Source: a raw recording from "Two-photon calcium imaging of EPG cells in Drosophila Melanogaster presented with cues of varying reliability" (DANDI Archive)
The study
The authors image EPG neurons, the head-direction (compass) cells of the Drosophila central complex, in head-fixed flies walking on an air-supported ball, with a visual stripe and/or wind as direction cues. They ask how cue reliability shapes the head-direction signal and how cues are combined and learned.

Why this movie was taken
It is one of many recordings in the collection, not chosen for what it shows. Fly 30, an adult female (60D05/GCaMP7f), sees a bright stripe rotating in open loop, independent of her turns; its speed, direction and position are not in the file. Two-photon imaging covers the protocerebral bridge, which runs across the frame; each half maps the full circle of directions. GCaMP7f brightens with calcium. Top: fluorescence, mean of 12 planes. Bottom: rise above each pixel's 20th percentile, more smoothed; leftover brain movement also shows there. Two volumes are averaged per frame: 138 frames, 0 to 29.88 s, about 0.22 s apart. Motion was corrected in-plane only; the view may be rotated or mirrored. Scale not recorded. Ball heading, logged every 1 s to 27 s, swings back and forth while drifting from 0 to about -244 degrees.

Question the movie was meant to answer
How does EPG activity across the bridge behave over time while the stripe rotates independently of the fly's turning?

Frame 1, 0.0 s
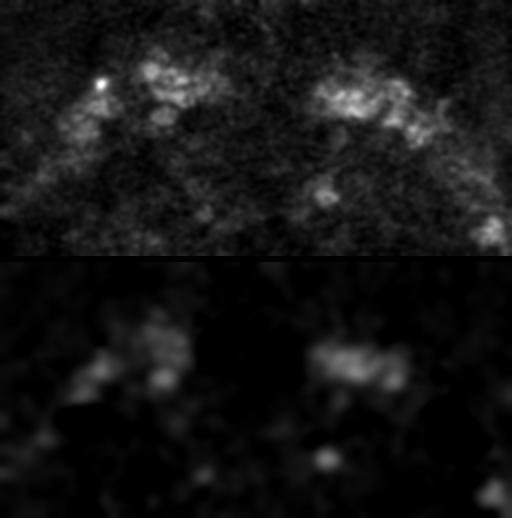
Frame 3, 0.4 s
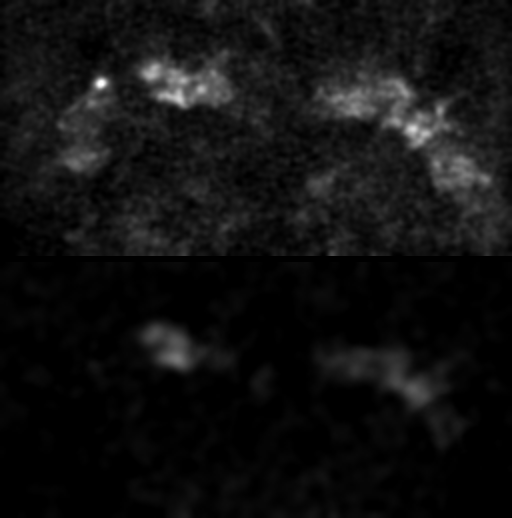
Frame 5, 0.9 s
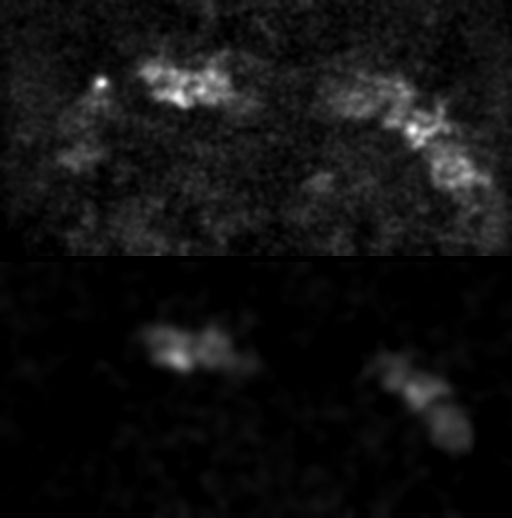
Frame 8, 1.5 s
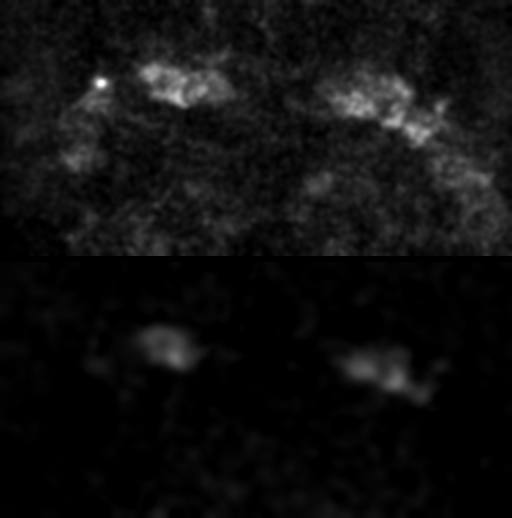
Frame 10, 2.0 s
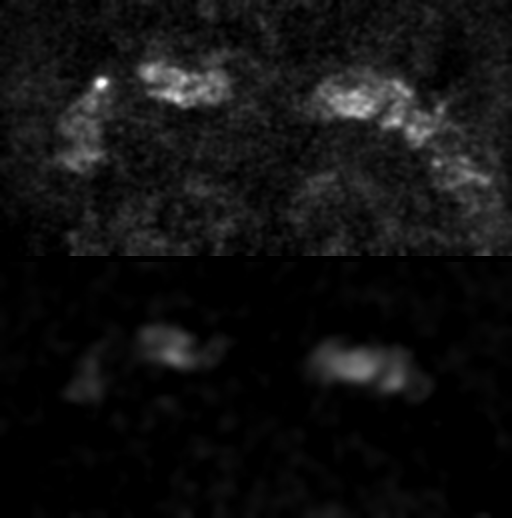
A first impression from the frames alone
One sector of the compass map is where the bump either skips or takes the way back. Seen: backward movements at 0.0 to 0.7, 2.0 to 2.6 and 29.1 to 29.9 s all start with one half active at inner or mid-arm terminals and end toward its outer tip. Between them, from about 0.9 to 1.7 s, the bump moves in the same direction as the later circling. The forward skips near 14.0 and 27.4 s cross that same inner-to-outer stretch, with weak activity spread along much of the bridge. At 4.1 s the bridge shows a similar spread pattern, with that outer tip weakly on before its main pulse. On many other turns (10.0, 17.9, 25.5 s) the sector is crossed with the other half's outer tip bright. Inference: these events may be one phenomenon. Drive might be weak in this sector, for example when the stripe is poorly visible, so the bump flows through, jumps, or returns by the shorter route when the input reappears. This would be a choice of route on the ring rather than separate wandering, skipping and reversal. The 26.5 s skip lies elsewhere and does not fit. The 0.0 s start is affected by settling focus.

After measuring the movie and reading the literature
Fly compass loses, then regains, a steady rotation
In one 30-second clip from one fly shown a circling stripe, the compass signal went round steadily about once every 1.95 seconds for most of the clip, moved backwards three times and leapt forward once or twice, but these lapses are too few and scattered to show that one part of the compass map is special, and their cause is unknown.

The test this claim needs, events plotted against the stripe's true position, cannot be run: no file holds that position. What follows describes one clip from one fly.

The fly compass is a ring of EPG neurons whose hill of activity appears twice on the protocerebral bridge. I straightened the bridge and followed both copies through 138 frames. From about 4 to 28 s the hill circles at 184 degrees per second with 16 degrees of scatter. The paper's protocol includes 180 degrees per second, so following the stripe is likely but inferred.

All three backward movements are seen, in frames 2-5, 9-13 and 134-137, and both bridge halves agree. The first is weakest: no single step exceeds the strict null, and it touches the start of the record. One of the two listed in-sector skips is secure (27.5 s). The other (14.0 s), and the spread pattern at 4.1 s, lie within what steady rotation plus noise gives. A probable skip at 26.6 s lies elsewhere on the ring.

Imaging could have shaped part of this. Each frame averages two volumes and all 12 planes, and calcium decays slowly, so any jump will look like weak activity spread along the bridge. That accounts for the appearance of the 27.5 s skip without weak drive. Frame 1 has a position offset. Averaging would not make both halves run backward over several frames.

The sector claim is not supported. Twelve of about 13 forward passes cross it normally. Clustering by ring phase gives p=0.12 for the five listed events, 0.45 with the 26.6 s skip and 0.53 for the four better events. Two values near 0.05 are post hoc and rest on weak or truncated events. In the other four open-loop movies, none shows significant clustering.

The route idea also fails its simplest check. If the hill went backward because that was shorter, it should be about half a turn behind when it turned. Measured from the fitted clock, the lags at onset were about 130, 3 and 52 degrees, so in 0 of 3 cases was backward the shorter way at onset. The clock is extrapolated, so this weakens rather than eliminates the idea.

What remains is intermittent locking: the hill loses more than a turn relative to the clock before lock-on and falls behind at the end. The cause is untested. A stripe that stopped or reversed, weaker turning by the fly early and late, or fading visual drive would all fit.

Two of four other open-loop movies show back-and-forth movement, none shows sustained lock, and the closed-loop movie shows no reversals. The nearest opened related paper, PMC9729112, rotates a bar ten times slower and discards positions behind the fly. The source plots this type of trial in Extended Data Fig. 7, which I could not see.

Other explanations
1. One weak sector with route choice (reader; about 8%). For: the second and third reversals and the 27.5 s skip start at fitted clock phases 322, 308, 347; cue positions behind the fly (150-210 deg) are treated as unseen in PMC9729112; one top-row panel is missing on the fly's right. Against: p=0.12-0.53 by ring phase; 26.6 s skip elsewhere; 12 of about 13 passes ordinary; onset lags do not favour the backward route; 0 of 4 other movies cluster.
2. Behavioural state sets locking (about 15%). For: mean ball change 22 deg per s in 0-4 s, 50 in 4-24 s, 19 in 23-27 s. Against: 1 s sampling, no ball data at 29 s, rotation persists at 24-26 s.
3. The stripe started late, stopped, reversed or jumped (about 15%). This is the reader's own refuting case and cannot be excluded; it would explain backward motion from a small lag. Other clips show no common schedule, but their stimuli may differ.
4. Pull back to a resting position when visual drive is weak (about 5%): two of three reversals occur with low amplitude, but n=3.
5. Projection, averaging or decoding artefact (about 2% for the later reversals; considerably more for single-frame skips).

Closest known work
PMC9729112 (opened, passages) is the nearest opened paper beside the source: EPG cells, open-loop bar at about 18 deg/s, offset and mutual information, cue positions behind the fly excluded as unseen. Differs: ten times slower; no reversals, skips or sector effect in passages read. 
PMC12321575 (source, opened in part): same data set; fly-to-fly differences in tracking; shifts sometimes followed, sometimes not. 
PMC12724720 (opened, passages): visual ER neurons tile the view and inhibit EPG cells; no fast rotation. 
PMC5306390 (abstract only): bridge model with response and locking to external stimuli. 
PMC5440168 (searched for open loop, no match). PMC8115876, PMC7753972 (not available). Kim et al. 2017 on jump versus flow: memory and reference list only. 
Left as new: a description, in one clip, of about a dozen turns of lock with loss at both ends; no new mechanism.

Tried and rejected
Against the sector reading: clustering by ring phase p=0.12, 0.45, 0.53 and by clock phase p=0.30. In its favour but weak: clock phase p=0.054 (post hoc, includes two weak events) and shift test on three reversal onsets p=0.044 (n=3, one cut off by the start, chosen from the same data). Against my own slip reading: onset lags of -130, -3 and -52 deg do not make backward the shorter way; fitted speed 184 rather than 180; the first reversal has no step beyond the null 1st percentile; none of the other 4 open-loop movies shows sustained lock. Skips at 14.0 and 4.1 s: within the null. Amplitude by phase: no single weak sector, lows of 0.54-0.66 at 0-60, 120-150 and 180-210 deg. Bump against ball turning in other open-loop movies: correlation -0.16 to 0.13. Not run: a mechanistic simulation of slipping, and any test against stripe azimuth (no data).

